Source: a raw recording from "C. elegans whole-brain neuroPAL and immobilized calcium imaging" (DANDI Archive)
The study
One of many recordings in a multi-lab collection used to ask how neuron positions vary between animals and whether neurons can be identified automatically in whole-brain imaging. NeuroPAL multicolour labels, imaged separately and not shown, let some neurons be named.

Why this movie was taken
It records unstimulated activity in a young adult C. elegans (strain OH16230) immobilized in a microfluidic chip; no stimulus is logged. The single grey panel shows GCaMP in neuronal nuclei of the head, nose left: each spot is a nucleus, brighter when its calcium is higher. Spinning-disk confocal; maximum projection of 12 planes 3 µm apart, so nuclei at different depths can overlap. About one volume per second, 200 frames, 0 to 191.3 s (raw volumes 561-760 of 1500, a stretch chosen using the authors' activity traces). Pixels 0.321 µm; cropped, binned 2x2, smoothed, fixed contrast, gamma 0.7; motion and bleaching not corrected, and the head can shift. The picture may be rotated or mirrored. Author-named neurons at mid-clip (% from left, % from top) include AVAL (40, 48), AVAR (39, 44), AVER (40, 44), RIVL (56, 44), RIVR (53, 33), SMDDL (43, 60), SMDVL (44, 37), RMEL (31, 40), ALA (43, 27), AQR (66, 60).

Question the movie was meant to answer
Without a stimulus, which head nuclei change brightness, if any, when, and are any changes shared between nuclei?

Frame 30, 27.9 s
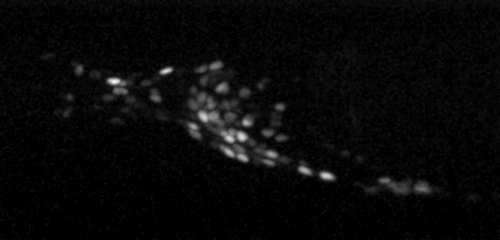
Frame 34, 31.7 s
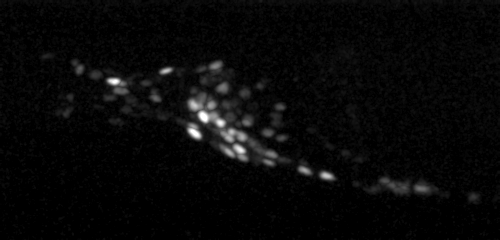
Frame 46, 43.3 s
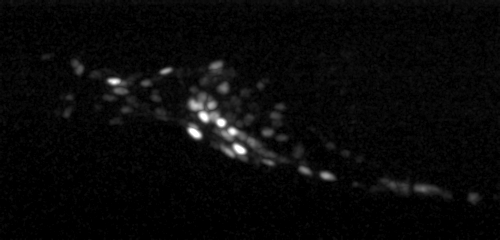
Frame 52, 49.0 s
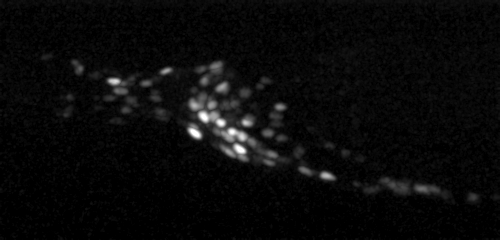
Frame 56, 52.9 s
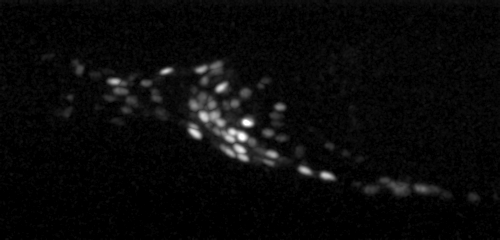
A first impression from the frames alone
Exit attempts from the reversal-like state are spaced about 21-25 s apart, although only some succeed. AVAL first rises at about 25 s and the turn-like burst starts at about 47 s (about 22 s later). AVAL rises again at about 77 s, the failed burst starts at about 101-103 s (about 25 s), and the next attempt starts at about 122-124 s (about 21 s). The plateaus last very different times, yet the attempts are similarly spaced. Inference: a slow recovery or accumulation process may schedule the attempts, with a separate, variable step deciding success. That would differ from a single memoryless hazard of leaving. Only three intervals are available, so chance is a live alternative.

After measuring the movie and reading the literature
Failed reversal exits recur; no common timer
In all four immobilized worms examined, forward/turn neurons once briefly lit up without lastingly ending the 'reversal' brain state; the waits before such attempts were about 20-24 s in one worm but 24 to at least 67 s in the others, so no shared timer is supported and a per-worm timer is unproven.

The test this claim needs, the interval distribution over full 1500-volume recordings, could not be run: only 191 s excerpts are available. On those, a common timer fails and a per-animal one is undecided.

An immobilized worm's head neurons alternate between a reversal-like state, led by AVA, and an opposing forward/turn state. In the main movie the AVA group switches on at 27.9 and 78.0 s, and forward/turn nuclei including RIVL and SMDVL ignite at 47.6, 102.1 and 123.6 s. The three waits are 19.7, 24.1 and 21.5 s. The 102 s burst fails: it starts as fast as the lasting exits, but collapses while 6 of 6 AVA-group nuclei dip 18-58% and recover. This part is seen.

Failed exits occur once clearly in each of the 3 other animals, 4 of 4 in all: forward nuclei rise and reversal nuclei dip 30-76%, then recover. The spacing does not carry over. The waits are 24.1 and 38.6 s, 36.3 and at least 67.1 s, and 49.9 and 52.5 s, so 5 of 9 waits lie outside 20-25 s.

Is the hazard memoryless? Without dead time a constant hazard is disfavoured (P = 0.02-0.05); with 10 s dead time it is not (P = 0.11-0.54). Against my reading, waits are somewhat alike within animals (P = 0.06, 0.017 or 0.09 by definition). Four animals with different average rates would produce that without any accumulation. RIVL and SMDVL also rise at 9 s with no reversal to exit, and one animal shows a reversal-group dip without an attempt. Cause and mechanism are untested: nothing was perturbed.

The projection could mix overlapping nuclei and the display clips AVAL, which affects dip sizes but not the onsets shared by many separated, opposite-signed nuclei. Excerpting matters more: clips were chosen for large shared changes and last 191 s, so switching is over-represented and long waits are cut, which can make intervals look regular. Group averaging did not create the bursts; single nuclei show them. Reversal identity is by AVAL in two animals and by opposing clusters in the two without a named AVA.

The nearest paper opened, PMC7338056, already reports a reversal-to-turn rate that rises with time and feedback from turning neurons; PMC6624016 gives a characteristic reversal time in immobilized whole-brain data. What remains new is small: incomplete exits described in four animals. The source paper could not be opened. I hold to ordinary two-state competition with variable ignition, about 65%.

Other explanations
1. Animal-specific accumulation or recovery scheduling attempts: fits 2 of 4 animals well (19.7/24.1/21.5 and 49.9/52.5 s). In a third, it fits only if timed from AVA recovery (24.1/26.6 s; 38.6 s otherwise), and then the main movie becomes less even (third wait 15 s). The fourth (36.3/at least 59-67 s) does not fit. P = 0.017-0.09 within animals. About 28%.
2. A universal 21-25 s timer: 5 of 9 waits fall outside (36.3, 38.6, 49.9, 52.5, at least 67.1). Under 3%.
3. External rhythm such as the defecation cycle (abstract of PMC12507281 only): gut not imaged, untested. About 2%.
4. Artefact: under 2%; opposite-signed changes in neighbouring nuclei, smooth slow drift, no duplicates, unsaturated cells agree.
Separate success step: seen in 1 failure only. The nucleus at (305,170) did not rise (-0.11 by +8 frames, against +0.52 and +0.84); it may simply be slow.

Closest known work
Nearest: PMC7338056 (Wang 2020; opened). Same: reversal-to-turn rate rises with time in the reversal, reversal survival is not exponential, turning neurons including RIV feed back to end reversals, modelled by fading inhibition to a threshold. Differs: moving, mostly stimulated animals, seconds timescale; failed attempts not timed in the passages read.
PMC6624016 (Brennan & Proekt 2019; opened). Same: immobilized whole-brain data; reversals have a characteristic time scale; exit time predictable; backing bouts broken by short forward states. Differs: no timing of failed exits in the passages read.
PMC12768384 (opened): dwell histograms, mean 12-20 s; no attempts. PMC8570696 (opened): RIM stabilises both states; no attempts. PMC13661047 (opened): AVA/RME and SMD clusters; no dwell analysis found. PMC4798983 and PMC11317559: abstracts only.
Left as new: only the description of incomplete exits, 1 clear case in each of 4 animals, and unproven within-animal similarity of waits.

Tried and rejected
Universal 21-25 s interval: rejected, 5 of 9 waits outside. Earlier pooled uncensored test (P = 0.004) and tests with rounded waits: replaced by censored fits on exact waits.
Borderline events reported, not counted: in rec_16013636 at about 132 s, forward nuclei reach 16-46% of forward level but AVAL dips 2%. In rec_16013642 at about 68 s, two reversal-group nuclei dip 24% with no forward rise above 0.02, so reversal-side dips can occur without an attempt. In rec_16013635 two of four forward nuclei reach only 42-48% in the failed burst.
Depth of the initial rise did not predict success.

